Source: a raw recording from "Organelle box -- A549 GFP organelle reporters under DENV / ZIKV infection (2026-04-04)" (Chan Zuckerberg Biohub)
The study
Live A549 human lung adenocarcinoma cells, each well carrying one GFP-tagged organelle marker, were imaged in 3D on a spinning-disk confocal, uninfected or infected with dengue or Zika virus. For this marker there is one well per condition, with nine fields each.

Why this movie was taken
It is one field of the dengue well (D2) in a systematic collection, not chosen for what it shows. Left: GFP-tagged EDC4, a P-body marker, as a maximum projection that may not span the whole cell depth; gamma 0.7, fixed contrast, and the brightest parts can saturate. Right: label-free phase, one plane, reconstructed from brightfield. There are five frames, at 0, 6, 12, 18 and 24 h after the first; filming began a few hours after virus was added, and the dose is not given. Scale 0.352 µm per pixel. No channel reports which cells are infected. Cells can move, divide or detach unseen between frames. Bleaching, drift and focus are uncorrected. Fields of one well may overlap and are not independent replicates.

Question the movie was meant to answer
Do the EDC4-GFP signal and the cells' appearance in phase change over 24 h in a well given dengue virus, and how does this compare with the uninfected and Zika wells?

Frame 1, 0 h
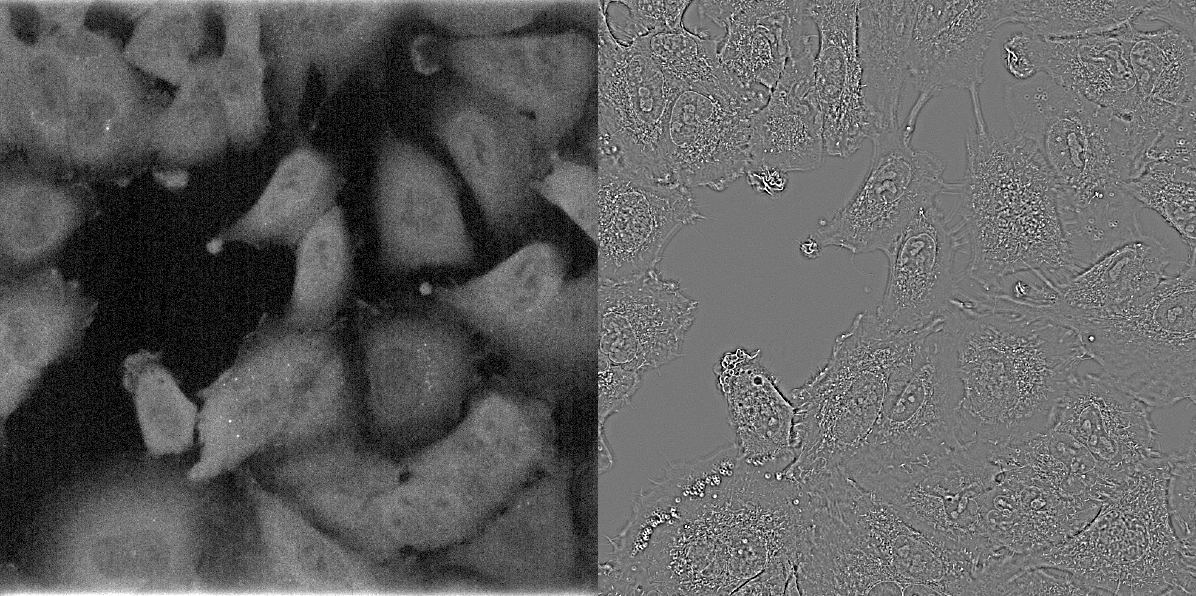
These A549 lung epithelial cells carry GFP on EDC4, a scaffold that gathers the decapping enzyme DCP2 and its cofactors, including DCP1. Decapping exposes mRNA to the 5′–3′ exonuclease XRN1, and these proteins, with repressed mRNA, condense into P-bodies that exchange molecules with a soluble pool. Dengue brings a capped, positive-strand RNA into this system and copies it on remodelled ER membranes. In other work, flavivirus 3′ UTRs stalled XRN1, dengue RNA bound the P-body helicase DDX6, and infection disrupted P-bodies (PMC3939463). The movie asks whether EDC4 redistributes and whether cells stay healthy.

At this early stage most detectable EDC4 is diffuse through the cell bodies. About twenty distinct puncta, probably P-bodies, stand out in a few cells. The broad cell bordering the open gap has several well-separated ones. A dimmer cell farther inside the sheet has many fine ones clustered on one side of its nucleus, and a bright one lies beside a nucleus in the upper-left group. Small or out-of-plane puncta could be missed. Sparse puncta are therefore the starting state here, and without an infection reporter they cannot be credited to virus. Most cells are flat and spread, with granular cytoplasm and visible nuclei and nucleoli, in a layer not yet confluent. One compact cell at the gap has a ruffled or blebbing end and a vacuole-like inclusion; it may be retracting or stressed, from whatever cause.

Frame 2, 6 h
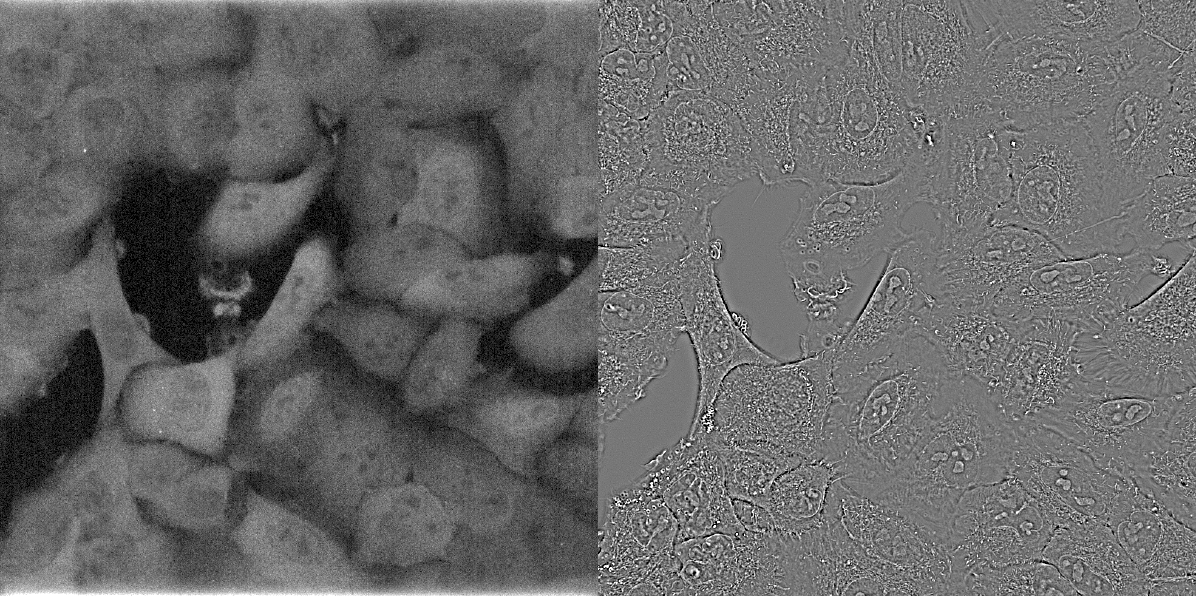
The epithelial cells are spreading and migrating into open space, so the sheet is closing rather than failing. Cell-free area has dropped from about 14% to 4% of the field: a thin, stretched cell now spans the gap with concave free edges, as expected of a cell under tension between attachments, and another cell borders it with a curled, ruffled protrusion. Six hours is long enough for cells to change places, so the broad punctate cell and the blebbing cell cannot be traced with confidence. The latter may have respread, moved or detached.

EDC4 remains mostly diffuse, and distinct puncta have fallen from about twenty to fewer than ten. One bright spot lies in the upper-left group, and a compact, block-shaped cell beside the gap holds two or three. The bright curls in the gap are membrane ruffles, not P-bodies. P-body dispersal could explain the fall, but so could cell turnover in the field or focus. Bleaching is less likely, because the diffuse signal in the cells has not dimmed. That signal also overlies nuclei and dims at nucleoli, so some may be nuclear GFP or autofluorescence rather than soluble cytoplasmic EDC4. Most cells stay flat with clear nucleoli, showing no widespread cytopathic effect; that does not exclude infection.

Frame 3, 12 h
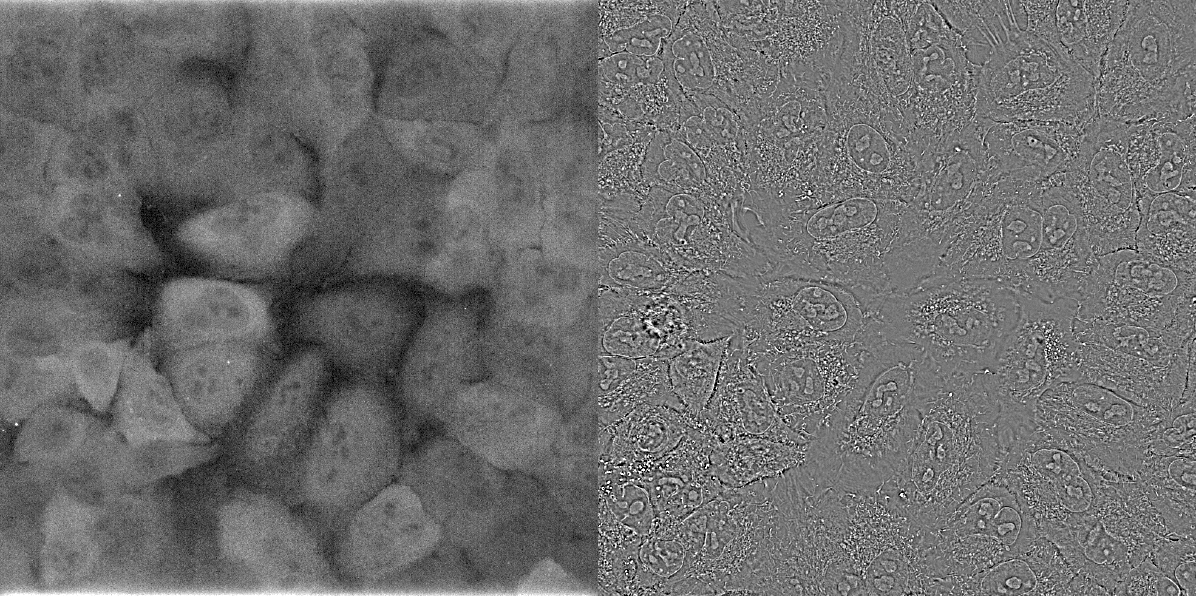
The epithelial cells have closed the sheet. In phase, thin, smooth lamellae now meet across the former gap, while the same places look dim in GFP, probably because so little cytoplasm lies there. Crossing a few tens of micrometres in six hours fits crawling and spreading, perhaps helped by division, which the sampling would miss. The stretched bridging cell and curled protrusion are no longer recognisable.

EDC4 is still mostly diffuse, with only single, isolated puncta in a few cells on the left side of the field, the brightest in a dim cell at the very edge. Their number has hardly changed since 6 h, so there is no continuing steep loss. One central cell has cytoplasm brighter than its nucleus, supporting a soluble cytoplasmic pool, although nuclear signal persists.

Most cells keep intact nuclei and nucleoli, though several nuclei are lobed or notched, as A549 nuclei can be without infection. One dense, granular cluster at the left could be a dying cell or debris on or inside a neighbour; a single cluster cannot be attributed to dengue.

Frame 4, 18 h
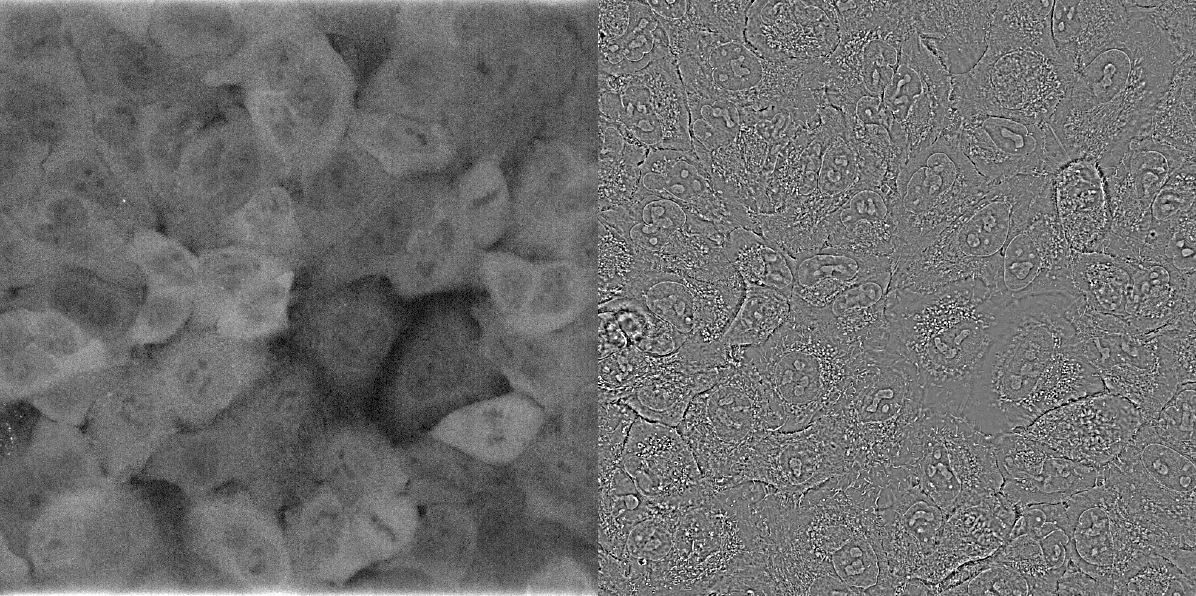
The epithelial cells are still proliferating, so the layer is growing denser, from roughly 50 to 60 nuclei in view. A compact, rounded cell on the right side of the sheet has a sharp outline in phase, and a straight bar about 11 µm long crossing its middle excludes EDC4-GFP; this is most likely a metaphase plate, with the marker spread through the cytoplasm after nuclear envelope breakdown. A bright cell near the bottom has an equally sharp bar and no visible nuclear outline, so it is probably in metaphase too. Left of centre, small, bright cells sit in adjoining pairs and are probably recent daughters, though their divisions fell between frames. Compact cells probably look brighter partly because they are thicker, so this need not mean more EDC4.

EDC4 remains mostly diffuse. The exception is a dim cell at the left edge, near the bright spot of 12 h, which now shows a cluster of small puncta; they could be P-bodies or autofluorescent granules. P-bodies dissolve in mitosis in other human cells (PMC3534667), but most interphase neighbours lack clear puncta too, so that cannot be tested here.

The dense cluster at the left persists without clear spread, now as rounder, smoother bodies beside or above living cells. Continued division argues against widespread toxicity, but does not show that the dividing cells are uninfected.

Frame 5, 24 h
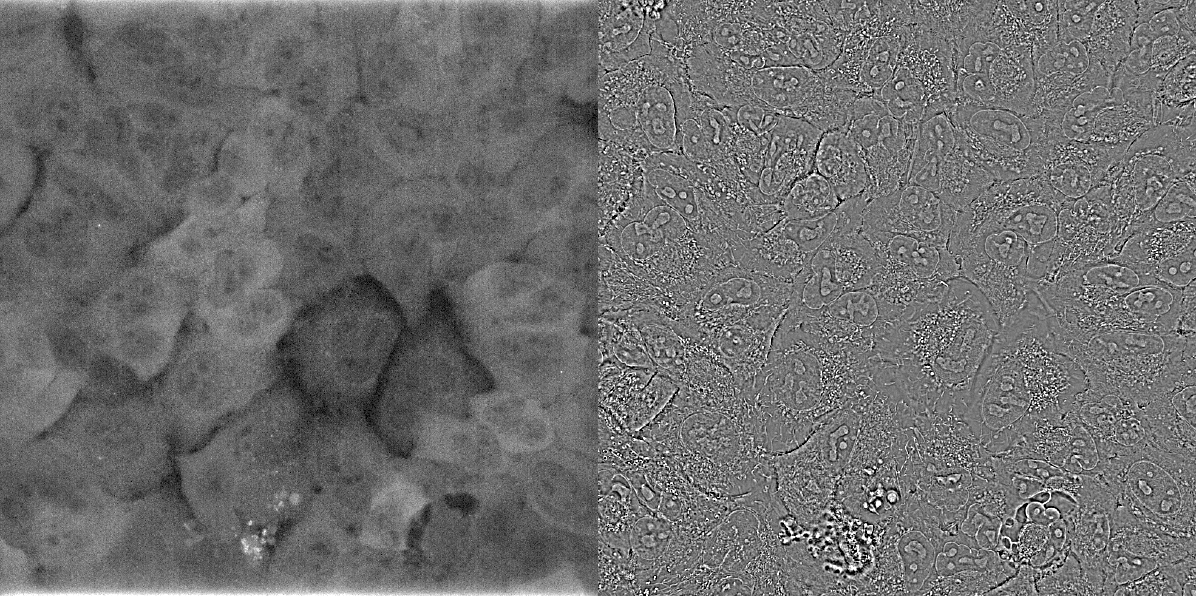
The layer stays confluent and mostly intact, but local damage has appeared near its lower edge. A cell there has probably died: phase shows a heap of coarse granules and blebs about 35 µm across, with detached round bodies nearby, absent at 18 h. Its irregular GFP clumps are more likely condensed cell remains or autofluorescence than P-bodies. To the right, large vacuoles surround a rounded, granular core in another cell, and dark voids in GFP, the largest about 11 by 6 µm, show that they exclude EDC4. One cell engulfed by another, macropinocytic swelling or early death could explain this; dengue could too, but crowding or ordinary turnover cannot be excluded. More debris has appeared at the upper-left corner.

Elsewhere, most nuclei and nucleoli are intact, but several nuclei are lobed or bent around a rounded, granular zone. In Zika infection, ER and viral RNA gather in perinuclear compartments of 50–300 µm² (PMC10754076), so a dengue compartment is possible; crowded organelles beside an ordinary indented nucleus would look the same in phase. The metaphase-like cells are no longer recognisable, while compact adjoining pairs, one lower on the right and one with sharp outlines left of centre in the upper half, probably reflect recent divisions. The older dense cluster at the left is no longer recognisable, so it was cleared, moved or detached.

EDC4 remains diffuse with rare puncta. Their number fell early and has stayed low, and no new P-body build-up is seen. Only the uninfected and Zika wells can show whether this damage is unusual.

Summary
EDC4 is a scaffold of the mRNA-decapping machinery and partitions between a soluble pool and P-body condensates. Dengue RNA copied in the cytoplasm could disturb that balance, as other work on flaviviruses suggests. Here the marker is mainly diffuse throughout, and its nuclear overlap means that not all the signal is necessarily soluble cytoplasmic EDC4.

At 0 h the A549 layer was open, and about twenty distinct puncta were visible, some in a broad cell beside the gap and some around the nucleus of a dimmer cell inside the sheet. By 6 h the cells had spread across much of the space, one stretched between attachments, and puncta had fallen below ten. By 12 h thin lamellae had closed the sheet. At 18 h two cells were probably in metaphase, small adjoining pairs suggested recent divisions, and a dim cell at the edge held a cluster of small puncta. By 24 h the layer was crowded and mostly intact, but one cell near the lower edge had probably died, another was heavily vacuolated, and several nuclei were bent around a granular zone. Puncta remained rare.

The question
The movie answers this partly. Detectable EDC4-GFP puncta inside cells fell from about 23 to 9 between 0 and 6 h, then stayed at 5 to 7, while the diffuse signal did not dim. Few cells are involved, and faint or out-of-plane puncta can be missed. In phase, the main change from 0 to 12 h is sheet closure, followed by denser packing at 18 h and local damage at 24 h, although dense debris was already present at 12 and 18 h.

Comparison fields narrow the reading. A second dengue field and two Zika fields also lost puncta over the first 12 h, and an uninfected field, which started with only about four, ended with one, so the early fall cannot be called a dengue effect. The two Zika fields then regained them, from about 11–15 at 12 h to 26–32 at 24 h, with some cells holding many bright perinuclear puncta. This dengue field shows no such rise; the second dengue field rose to about 14. By 24 h, heaps of dead-cell material appear in both dengue fields and both Zika fields but not in the uninfected field with usable focus. That suggests more death in the virus wells, but one usable control field cannot establish it; a second uninfected field changed focal plane from 12 h. Nothing shows which cells were infected.

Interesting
First, two broad cells near the centre can probably be followed from 12 to 24 h. Coarse granules gather beside their nuclei, and by 18 h both have dim EDC4-GFP. They could be thin, low-expressing, stressed, senescent or infected; dim cells also occur in the uninfected field. The appearance is fairly certain, the cause unknown. Staining for dengue NS3 or dsRNA, lysosomes and endogenous EDC4 would help.

Second, the vacuolated cell and the bent nuclei at 24 h. The vacuoles exclude EDC4 and surround a rounded core, as in cell engulfment, but macropinocytosis or early death are possible. The granular zones could be viral compartments on gathered ER, yet indented nuclei beside granules also occur in the uninfected field. An ER marker with dsRNA staining, and frequent 3D imaging with a membrane dye and dextran, would separate these.

Third, puncta become rarer as the sheet closes. Cell density might influence P-bodies, but one of the clearest clusters at 0 h was in an interior cell, and the uninfected field had few puncta even while wide open, so open space alone is a poor explanation. Counting DCP1A-positive puncta at controlled densities, with and without virus, would test it.

